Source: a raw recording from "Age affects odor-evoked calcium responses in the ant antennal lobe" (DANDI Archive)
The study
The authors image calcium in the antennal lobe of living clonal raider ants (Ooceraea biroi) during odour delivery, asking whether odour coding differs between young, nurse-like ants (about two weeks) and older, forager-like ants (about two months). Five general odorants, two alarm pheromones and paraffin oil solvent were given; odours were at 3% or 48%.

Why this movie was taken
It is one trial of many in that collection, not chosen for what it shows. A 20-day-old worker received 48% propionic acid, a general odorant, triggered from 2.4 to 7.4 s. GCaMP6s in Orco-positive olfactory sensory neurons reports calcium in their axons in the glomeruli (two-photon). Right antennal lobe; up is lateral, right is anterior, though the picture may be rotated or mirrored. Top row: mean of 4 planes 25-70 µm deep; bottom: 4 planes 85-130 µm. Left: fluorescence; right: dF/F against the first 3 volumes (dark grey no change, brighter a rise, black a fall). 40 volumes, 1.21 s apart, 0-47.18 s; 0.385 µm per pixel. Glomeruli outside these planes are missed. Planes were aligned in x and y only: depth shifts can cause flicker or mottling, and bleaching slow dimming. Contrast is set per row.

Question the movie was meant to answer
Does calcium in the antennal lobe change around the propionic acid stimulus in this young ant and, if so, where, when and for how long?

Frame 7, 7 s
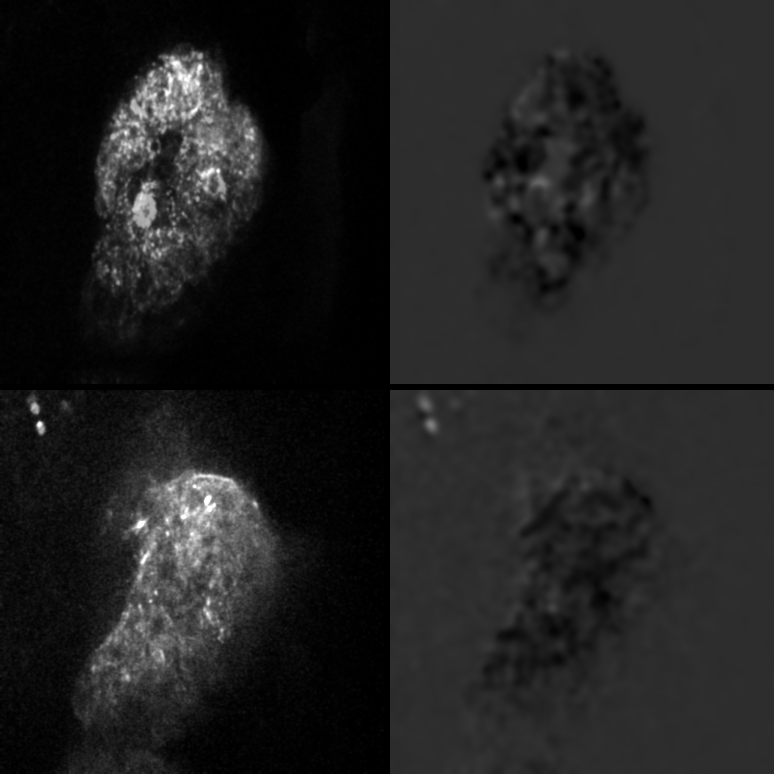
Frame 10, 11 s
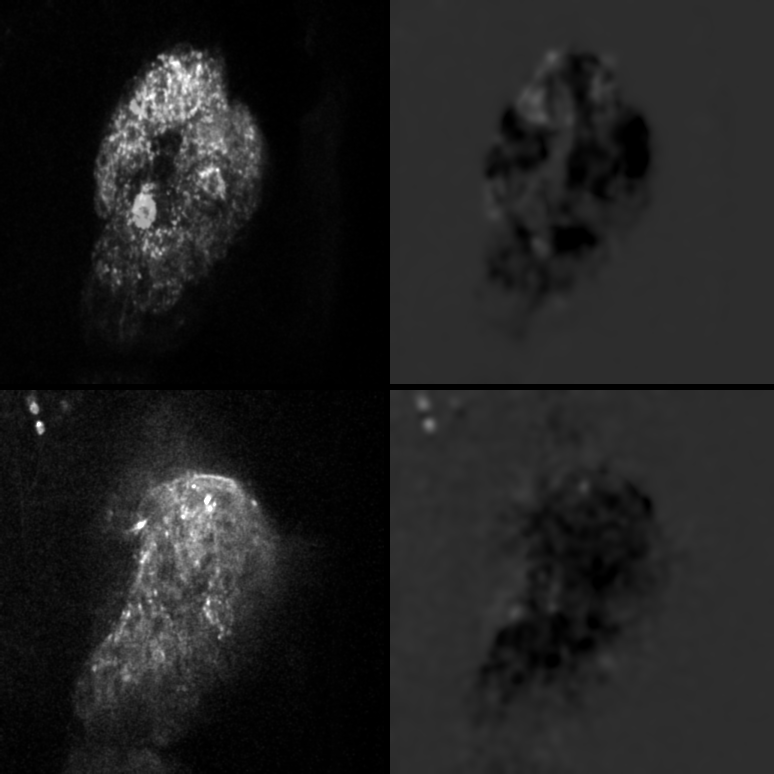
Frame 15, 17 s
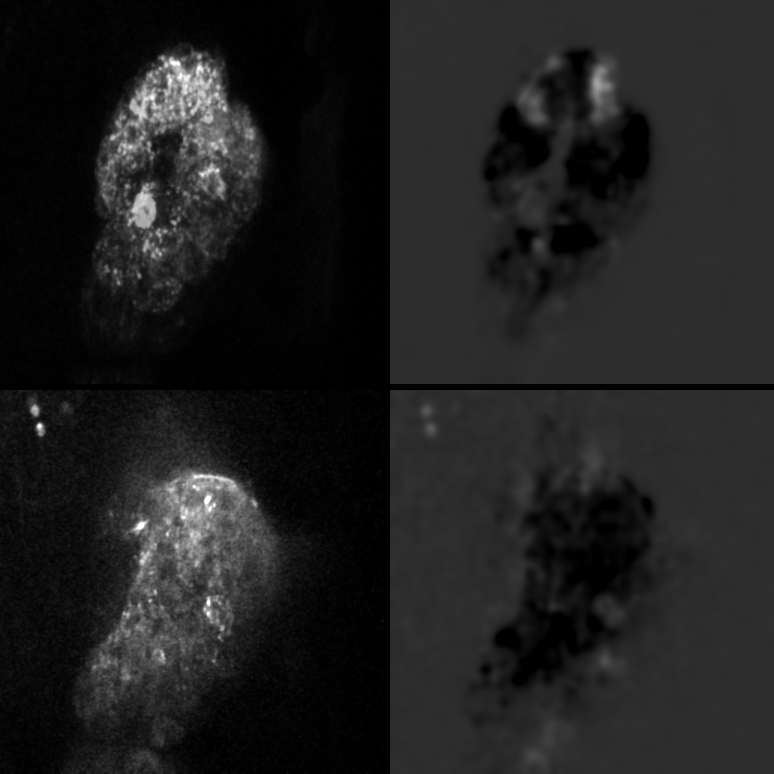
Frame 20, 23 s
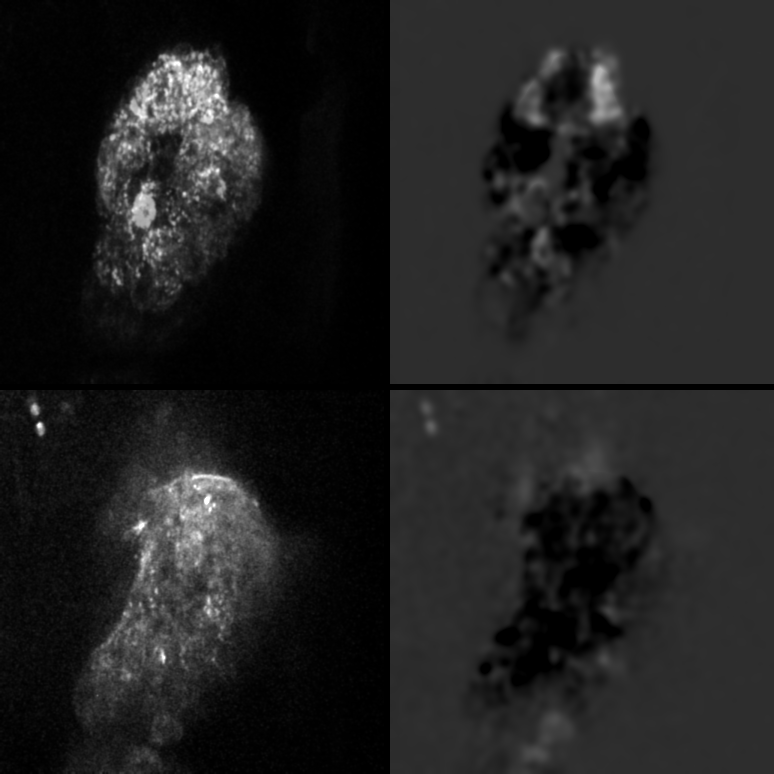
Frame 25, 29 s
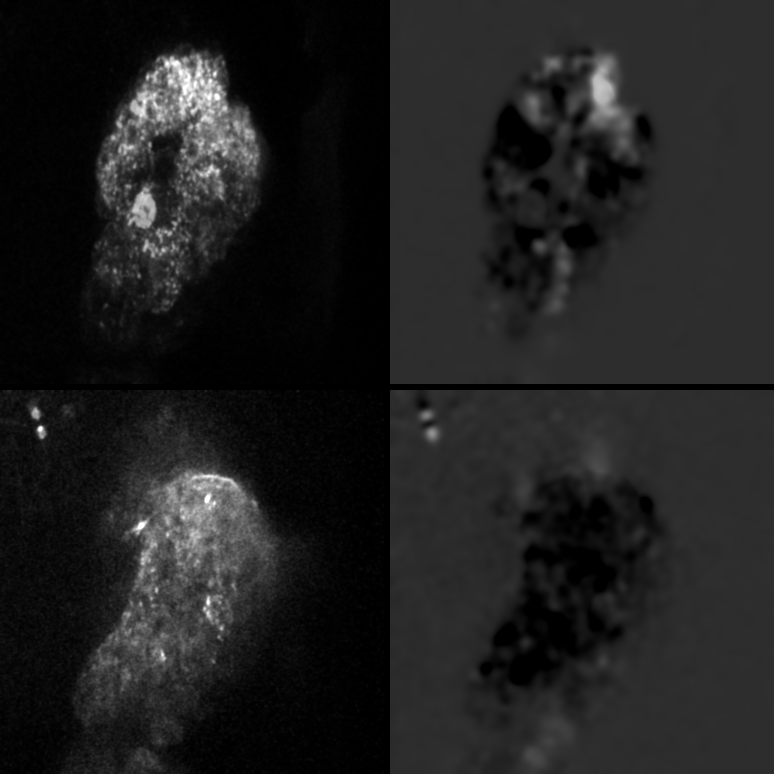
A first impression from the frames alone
Delayed, patchy, reversible fall in sensory-terminal signal after a 48% acid odour. Seen: discrete glomerulus-sized patches darken from about 8 s, just after the command ends. They are deepest at 13-16 s, and the shallow average is back at rest by 33-35 s. Most falling puncta keep their arrangement while dimming, and the larger bright cluster beside them barely changes. The notes report a similar map in a repeat trial of this ant. Known: odours can silence spontaneous firing of Orco neurons in flies, and GABA can act on sensory terminals in insects. Inference: part of the Orco array may encode this acid by withdrawing tonic calcium rather than by excitation, which excitation-only response maps would miss. Depth movement is superimposed and could contribute.

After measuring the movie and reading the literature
Acid odour trials dim ant smell map
In four of four trials with strong propionic acid, in three young ants, the glow of scent-sensing nerve endings fell by roughly a fifth over much of the smell centre, but without a solvent trial the odour is not proved to be the cause.

The decisive test, a solvent trial in the same ant, was not available, nor was a calcium-insensitive label. A pre-stimulus trend test was also unfavourable: in three of four shallow acid rows, drift over the first three volumes could account for most or all of the fall, although three points are noisy.

What is seen is a fall in sensory-terminal fluorescence in four of four 48% propionic acid movies from three young ants, with shallow troughs near 0.79-0.85 of baseline. In this worker 58% of the shallow lobe is down by more than 15% at 11-16 s. It begins in the stimulus window, by 4-7 s, rather than after it; in the same ant 3-hexanone raises the deep signal 1.75-fold by about 5 s.

The early fall looks like dimming in place. Puncta in falling areas correlate 0.94 with baseline, as in flat areas, while contrast shrinks to 0.74. Frames with equal puncta correlation (0.88-0.93) show 27-48% of area strongly down in acid movies but 7% in 3% isopropanol, from another ant. The shallow map repeats across two trials of one ant (r=0.77, shifted-map maximum 0.43). A match between ants was not found, with poor alignment.

Reversal is narrower than claimed. The shallow mean returns in two of four acid movies, both this ant. Here it returns partly because one fifth of the area rises to 1.45; only 36% of strongly fallen pixels recover and 40% stay low. No acid deep row recovers. By 34-42 s puncta correlation is about 0.8, so movement contaminates the late map. Each row averages four separated planes, so a shift in one plane could contribute unseen.

Reduced tonic calcium in many Orco terminals remains the best reading, at about 55%. Its cause is untested: receptor closure, interactions within a sensillum, inhibition in the lobe, or acid effects on indicator or antenna. Bleaching probably adds to the lasting losses.

The kind of effect is known. In flies, propanoic and acetic acid lower calcium in some Orco axon glomeruli, and inhibitory odours reduce constitutive receptor activity. The source paper itself reports a very small negative deflection in two glomeruli of young ants, while scoring responding regions by rises. What is left as new is breadth and patchiness, conditional on a solvent control and depth-registered single planes.

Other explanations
1. Bleaching or early-scan drift (about 20% as main cause; likely contributes, especially deep and in ants B and C). For: shallow pre-stimulus declines in 4 of 4 acid movies (-0.4 to -2.4%/s); deep rows and ants B and C stay about 0.8-0.85. Against: shallow reversal in both ant A acid trials; patchiness; fall correlates only 0.21 with baseline F; big bright cluster stable; plateau after about 18 s; isopropanol shallow about 0.96 for most of the clip.
2. Depth movement as main cause of the early fall (about 10%). Against: matched-correlation control and almost no rises at the trough (3% of shallow tiles >1.1). For: an odour-evoked repeatable displacement could give the same map twice; each row averages 4 planes 15 um apart, so a shift of one plane cannot be isolated; correlation later drops to about 0.8 and to 0.69 in the rising patches, so late rises and part of the recovery are suspect.
3. Acid quenching of the indicator or harm to antennal neurons (about 10%). GCaMP dims with acid (general knowledge); direct exposure of brain axons seems unlikely, but untested.
4. Solvent, airflow or humidity (about 5%). The paper says each ant was confirmed to have constant baseline with paraffin oil; no such movie to check.

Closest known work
Nearest: PMC5960692 (opened): Drosophila Orco ORN axon GCaMP; acetic and propanoic acid (1:200) gave negative responses in some glomeruli during the stimulus, sometimes followed by positive off responses. Same odour, cell class and sign; species, dose, duration (here tens of seconds) and extent differ.
PMC11265976 (opened): same species, odour and dose; small negative deflection in two glomeruli of young ants. Left as new: breadth over the imaged planes and patchiness, in 3 ants, if odour-caused.
PMC5676773 (opened): inhibitory odours reduce constitutive receptor activity and basal firing in flies, confirmed with glomerular GCaMP. Candidate mechanism, not tested here.
PMC6957311 (opened): odour-specific chloride maps in fly OSN terminals; strong antennal chloride increase to acetic acid without significant calcium responses.
PMC13733831 (opened, abstract only): spontaneous calcium activity in pupal O. biroi OSNs; says nothing in the abstract about adult tonic level.
PMC6451019 (not opened): ephaptic inhibition between fly ORNs.

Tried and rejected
Pre-stimulus extrapolation: did not clear bleaching or drift in 3 of 4 shallow acid rows; only three points, and some rows give absurd values such as 1.46 in isopropanol. Registering maps across ants: alignment too poor to claim or deny a shared map. Acid against 3-hexanone map: shallow r=-0.23 equals its null mean; deep r=-0.65 against null mean -0.20, but out-of-focus dilution of both maps could produce this. Baselines of successive trials as a bleaching test: laser and gain re-calibrated, order not established. Late rising patch as an off response: puncta correlation 0.69 at 34-42 s, so movement cannot be excluded. Light left of the lobe rises slightly at about 4-10 s: too small and of the wrong sign to cause the fall.

